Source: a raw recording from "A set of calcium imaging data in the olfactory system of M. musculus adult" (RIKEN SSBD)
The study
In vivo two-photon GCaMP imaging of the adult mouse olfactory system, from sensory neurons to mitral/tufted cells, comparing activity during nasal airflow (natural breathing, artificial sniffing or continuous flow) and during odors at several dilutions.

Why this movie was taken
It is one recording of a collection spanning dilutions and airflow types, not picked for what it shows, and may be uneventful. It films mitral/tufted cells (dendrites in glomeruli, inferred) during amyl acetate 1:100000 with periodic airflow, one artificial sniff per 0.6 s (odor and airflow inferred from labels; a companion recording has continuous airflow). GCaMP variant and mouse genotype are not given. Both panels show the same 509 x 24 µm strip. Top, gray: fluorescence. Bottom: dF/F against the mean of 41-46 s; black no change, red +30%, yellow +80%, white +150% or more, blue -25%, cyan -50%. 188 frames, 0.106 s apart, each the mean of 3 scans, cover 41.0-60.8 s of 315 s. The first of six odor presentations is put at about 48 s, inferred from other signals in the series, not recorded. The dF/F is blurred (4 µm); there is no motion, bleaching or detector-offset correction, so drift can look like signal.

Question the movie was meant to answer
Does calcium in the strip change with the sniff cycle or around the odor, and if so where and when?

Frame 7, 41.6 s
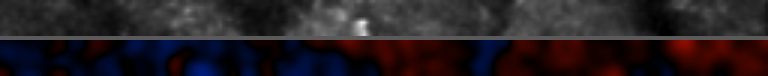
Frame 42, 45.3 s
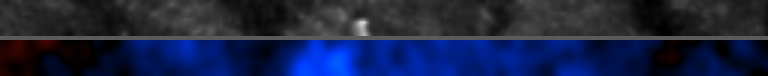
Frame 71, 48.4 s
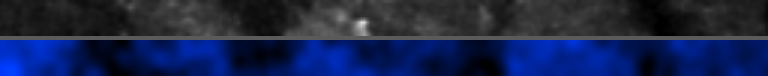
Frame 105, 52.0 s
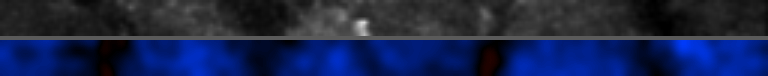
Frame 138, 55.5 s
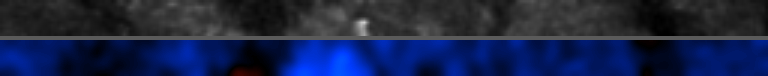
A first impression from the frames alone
A 1:100000 odor probably drives two separated glomeruli past +110%, and calcium stays high across the gap between sniffs. Both places leap within about 0.1 s at 48.9-49.0 s. In the textured patch the time line stays at or near the +150% limit until about 50.0 s, with only a slight dip near 49.4 s. Ordinary airflow responses in the same patch fall within 0.2-0.3 s. The odor response therefore bridges the sniff cycle instead of simply enlarging the rhythm. So strong and selective a response to so dilute an odor suggests high-affinity receptors with strong receptor-neuron convergence (inference). Prolonged glutamate release, regenerative tuft activity or slow indicator unbinding at high calcium could each fill the gap. The notes report a similar pair of surges with continuous flow, so the sniff pulses are not needed to make the pair.

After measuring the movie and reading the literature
Faint odor lights two glomeruli, spanning two sniffs
A very dilute odor strongly lit two separate relay stations in a mouse's olfactory bulb, and their glow had only partly faded when a second surge came about 0.6 seconds later, probably because each response outlasts that gap.

The olfactory bulb collects input from each receptor type into a glomerulus. The causal tests this finding needs, namely an odor trace, repeated presentations, single odor sniffs and imaging of receptor or glutamate input, are not in the supplied files. What follows rests on one presentation in each of two movies.

Seen: two separated glomeruli brighten together at 49.01 s, in 2 of 2 movies. Image shift is at most 0.3 px. The apparent plateau is largely a display limit, with 94-98% of the textured patch clipped white at its peaks. Unclipped, it peaks at +202% and +208% with a trough of +129%; the far end peaks at +142% and +144% with a trough of +78%. Calcium therefore stays high but falls by 37-45%. Averaging three scans and blurring could soften the trough only over about 0.1 s and 4 µm. The excerpt omits five presentations, so reliability is unknown.

The reader also missed neighbours: one glomerulus shows a modest two-peak response that returns to baseline between peaks, and another drops below its ordinary level.

Why does calcium stay high? The decline after the first surge closely matches that after the second, and two copies of one response beat a single plateau in 4 of 4 traces. Overlap of long responses is thus the simplest reading. Against it as the whole story, an added sustained component fits better clearly in 1 of 4 traces and slightly in 2 of 4. The mechanism remains open: lingering odor, long glutamate release, tuft activity and indicator decay are untested. At first the companion seemed to decay faster, which would have argued against the indicator; at matched amplitude that difference mostly vanished. The reader's contrast with the fast airflow rhythm is not diagnostic, because the baseline hides any pedestal under that rhythm.

With continuous airflow the pair recurs although the sniff rhythm is almost absent. Airflow pulses are therefore not needed in that one presentation. The surges are still roughly one sniff period apart (0.57-0.65 s by method), so the odor may have been pulsed on the same clock, which is an inference.

The nearest paper opened, PMC6597857, reports median odor response durations of 788 ms in superficial tufted and 1309 ms in mitral cells, longer than this sniff interval. PMC3610170 predicts odor time courses by summing sniff-triggered responses. Sparse sensitivity to low odor is known in receptor input (PMC9352350), though affinity was not measured here. What is left as new is this example alone, and the source paper, unread, probably plots it.

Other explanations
1. Sustained or regenerative tuft activity under the pulses, about 20% as a main cause. For: the fits above, and unexplained long mitral responses in PMC6597857. Against: similar decay after both surges and a 37-52% trough. A plateau alone fits worse in 4 of 4 traces. A mixture is not excluded.

2. Prolonged glutamate release or lingering odor lengthening each response, about 40% as a contributor (overlaps with the main reading). Not separable without a PID or glutamate imaging.

3. Slow indicator decay, about 40% as a contributor. My first fits gave slower final decay in the main movie (tau 0.36 and 0.33 s) than in the companion (0.21 and 0.15 s). At matched amplitude this mostly disappears: falls from 1.0 to 0.5 take 0.176 and 0.154 s versus 0.162 and 0.171 s; from 0.8 to 0.4, 0.222 and 0.126 s versus 0.146 and 0.132 s. The movies therefore do not exclude the indicator.

4. A response different in kind from the airflow rhythm, as the reader argues. Not diagnostic: F0 averages over sniffs and hides any pedestal under the ordinary rhythm. The fitted odor kernel in a steady train would leave trough/peak 0.36-0.45.

5. Motion, clipping or processing, under 2%. Clipping exaggerates the plateau only.

6. Surge not caused by odor, about 3%. Odor time is inferred; repetition at nearly the same time in the companion favours odor.

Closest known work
Nearest: PMC6597857 (Short and Wachowiak 2019; passages opened). With artificial inhalation and GCaMP6f, odor response durations have medians of 1309 ms (mitral) and 788 ms (superficial tufted), both longer than 0.6 s. Same: responses outlast a sniff interval. Differs: 0.25 Hz inhalation, single cells. Left as new: only this example, two glomeruli at 1:100000 amyl acetate with 0.6 s sniffs.

PMC3610170 (Blauvelt 2013; passages opened): predicts the odor time course in mitral/tufted imaging by adding a scaled sniff-triggered average at each sniff. Same summing model; differs in natural breathing and stated isoamyl acetate dilutions of 1:1000 to 1:10.

PMC8059884 (passages opened): glutamate input to mitral/tufted dendrites, with inhalation transients of 360-867 ms and tonic components that can grow with concentration. Differs in sensor and odors.

PMC9352350 (passages opened): one or few glomeruli respond to sub-picomolar to nanomolar odorants. Same: sparse, sensitive responses. Differs: receptor-neuron terminals.

PMC11908152 (passages opened): mitral/tufted glomeruli across concentrations, including isoamyl acetate; few respond at low concentration. Differs: no sniff-resolved gap in the passages read.

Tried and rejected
- Reading the dip from the colour panel: rejected because of white clipping.
- Grey-panel dF/F without the black-level constant (peaks above 3): inflated, replaced by the calibrated scale.
- Claim that the companion decays faster, so the indicator is not limiting: withdrawn after amplitude matching.
- Claim that neighbours keep exactly their ordinary activity: withdrawn; C is lower and B slightly higher during odor.
- Claim that surge spacing equals the sniff period to a few ms: narrowed, since methods give 0.52-0.65 s.
- Deconvolution with tau 0.15-0.35 s: the drive left in the trough depends on tau (0.05-0.46 in A), so it cannot decide the mechanism.
- Third-sniff shoulder: two-pulse residuals at that time are negative in the main movie.
- 1.67 Hz rhythm under continuous flow: amplitude 0.008-0.03, against 0.08-0.19 in the periodic movie by the same measure.

